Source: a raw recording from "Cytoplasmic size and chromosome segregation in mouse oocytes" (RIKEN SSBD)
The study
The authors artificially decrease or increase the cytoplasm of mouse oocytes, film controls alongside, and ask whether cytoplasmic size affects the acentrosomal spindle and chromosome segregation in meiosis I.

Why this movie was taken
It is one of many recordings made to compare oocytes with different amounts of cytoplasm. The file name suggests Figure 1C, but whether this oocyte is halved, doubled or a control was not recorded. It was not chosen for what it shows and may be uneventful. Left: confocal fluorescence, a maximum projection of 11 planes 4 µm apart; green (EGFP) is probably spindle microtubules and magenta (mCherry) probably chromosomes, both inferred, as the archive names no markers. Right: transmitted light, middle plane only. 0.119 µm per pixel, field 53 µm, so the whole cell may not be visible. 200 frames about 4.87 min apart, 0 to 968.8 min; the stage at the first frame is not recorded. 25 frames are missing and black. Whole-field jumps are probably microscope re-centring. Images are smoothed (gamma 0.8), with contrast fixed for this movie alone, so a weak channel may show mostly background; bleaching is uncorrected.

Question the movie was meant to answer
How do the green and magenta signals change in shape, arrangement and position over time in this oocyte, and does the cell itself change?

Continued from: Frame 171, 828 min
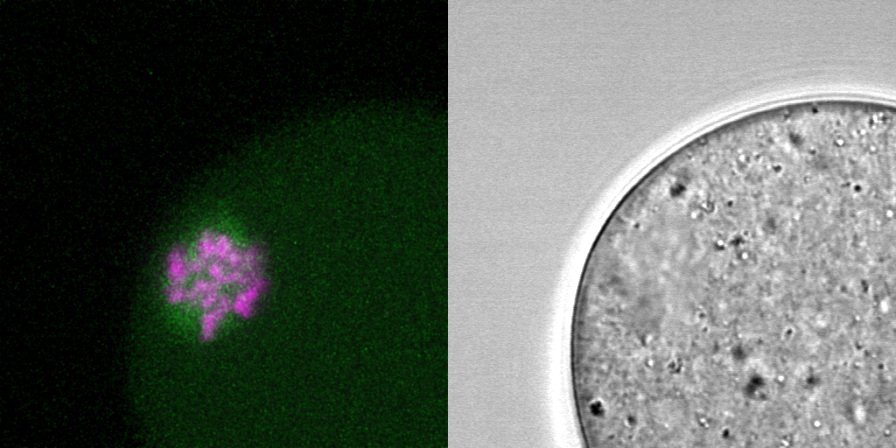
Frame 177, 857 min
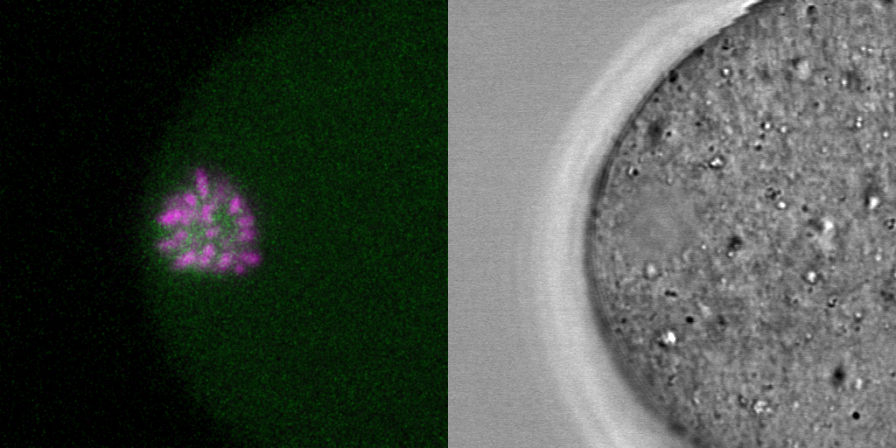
The oocyte remains in a metaphase II-like state, and the dyads still show no sign of sister separation. Close to 20 bodies stay across a disc roughly 11–13 µm wide. At 842 min EGFP-labelled microtubules bulge past two opposite sides, so the spindle is tilted; by 857 min they show mainly between the bodies. The spindle has probably turned so that it is viewed almost along its axis, which also fits the many rod-like dyads pointing outward around the rim. A body still projects from the rim, so alignment may remain imperfect. Doubling of the count would be expected if sisters had separated along the view axis, and none is apparent, which further supports arrest.

The chromosomes' centre fluctuates between about 8 and 11 µm from the visible cortex and ends at 8 µm, where it began at 828 min. The spindle therefore stays tethered near the cortex without net movement; rolling explains the swings better than actin flow pressing it outward. The smoother granule-free zone at 857 min suggests that the transmitted-light plane now cuts a spindle half rather than the chromosome plate.

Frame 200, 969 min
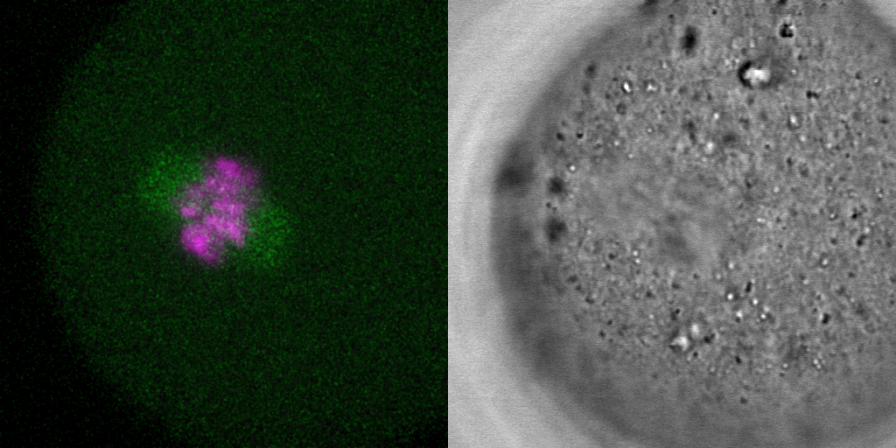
The oocyte stays metaphase II-like to the end of the recording, about 7.6 hours after its homologues separated, with no second anaphase. Roughly 20 bodies fill a 12–13 µm disc through 915 min; by 949 min the spindle shows itself side-on, with one continuous plate about 12–13 µm long and 5–6 µm thick between two broad microtubule caps. This view shows directly that no two sister sets have been pulled apart along the view axis, which strengthens, without proving, Emi2-mediated arrest. The spindle spans about 20 µm, and its blunt caps still fit acentrosomal poles. Slightly uneven plate edges leave perfect alignment in doubt.

The chromosomes' centre stays 8–12 µm from the projected oocyte edge until 920 min, then goes to 21 µm by 969 min. The oocyte itself is about 60 µm across, but its sharp section shrinks to about 50 µm by 949 min and 44 µm by 969 min, so the imaging plane following the chromosomes has left the equator. For a round cell with chromosomes near that plane, they would lie only 8–10 µm beneath the nearest cortex, much as before. The oocyte has therefore probably rolled, carrying the tethered spindle above or below the equator, rather than letting it sink inward. The blockier chromosomes at 969 min fit renewed tilting.

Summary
The oocyte passes through meiosis I and reaches a metaphase II-like state. It starts with an intact nucleus and diffuse chromatin (0–5 min). Cdk1 activation probably drives nuclear breakdown between 19 and 24 min. Microtubules then build a ball without visible centrosomal asters, ringed by condensed bivalents (88–127 min), with about 20 bodies countable at 219 min. Motors and stabilising kinetochore attachments probably produce the bipolar spindle and plate seen by 258–282 min, although an end-on spindle may have formed earlier.

The homologues separate between 501 and 511 min, about eight hours after breakdown, probably when APC/C releases separase. The spindle elongates through the cortex until its sets are about 30 µm apart (584–589 min), a polar body bulges out, and a contractile ring probably squeezes the midzone (521–579 min). The microtubule link fades from 589 min and is no longer distinct by 618 min.

No nucleus re-forms. The dyads gather around a new spindle (638–657 min), form a plate by 735 min and stay together to 969 min, fitting Emi2-mediated arrest. From 526 min mCherry between the separating sets is near background, so no lagging chromosome or thick bridge is evident.

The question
The movie answers the descriptive question clearly for this oocyte's main events, and partly for position and cell change. EGFP goes from diffuse to ball, bipolar spindle (341 min), constricted midzone (550 min) and second spindle (657–969 min), which supports its reading as microtubules. mCherry goes from diffuse chromatin to bivalents, plate, two sets and a second plate. The chromosomes' centre goes from 8–10 µm beneath the cortex around breakdown to 16 µm (97–156 min), returns to 12 µm by 239 min, and stays roughly 8–11 µm deep in meiosis II; the larger distances after 920 min fit rolling. These are projected distances, so rolling may contribute throughout.

The cell loses its nucleus and extrudes a polar body. Its curvature fits a diameter of about 55–60 µm, below the usual 70–80 µm for mouse oocytes (PMC4728387), and other recordings in the set show larger cells. This favours reduced cytoplasm and argues against doubling, but the treatment was not recorded. One oocyte cannot show whether cytoplasmic size affects the spindle or segregation.

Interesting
1. The spindle lies roughly parallel to the cortex at 341 min, obliquely at 511 min and almost pole-first by 526 min. Anaphase elongation or asymmetric cortical force may turn it. The swing is fairly certain, but out-of-plane tilt at 511–521 min blurs its timing, and its cause is unknown. Volumetric imaging with an actin or myosin reporter, plus acute inhibition at anaphase onset, could test this.

2. The chromosome sets move from 23 to 30 µm apart (555–589 min), then come to 18 µm by 618 min, just as the midzone signal fades. A stiff midzone may hold them apart until it disassembles. I have moderate confidence, because rolling foreshortens distances. Three-dimensional tracking and laser-cutting the midzone would test it.

3. The second spindle looks shorter than the first at 735–818 min (about 16–18 against 20–21 µm at half-maximum EGFP) but measures about 20 µm in the side views at 949–959 min. Its plate stays narrower, 12 against 15 µm. Spindle length may therefore follow the nearly unchanged cytoplasm while plate width follows chromosome content; in mouse–pig nuclear transfer, cytoplasm sets spindle size (PMC4728387). Confidence is low, since tilt or slow growth could explain the earlier short values. Comparing three-dimensional spindle sizes after changing chromosome number or cytoplasm separately would test it.

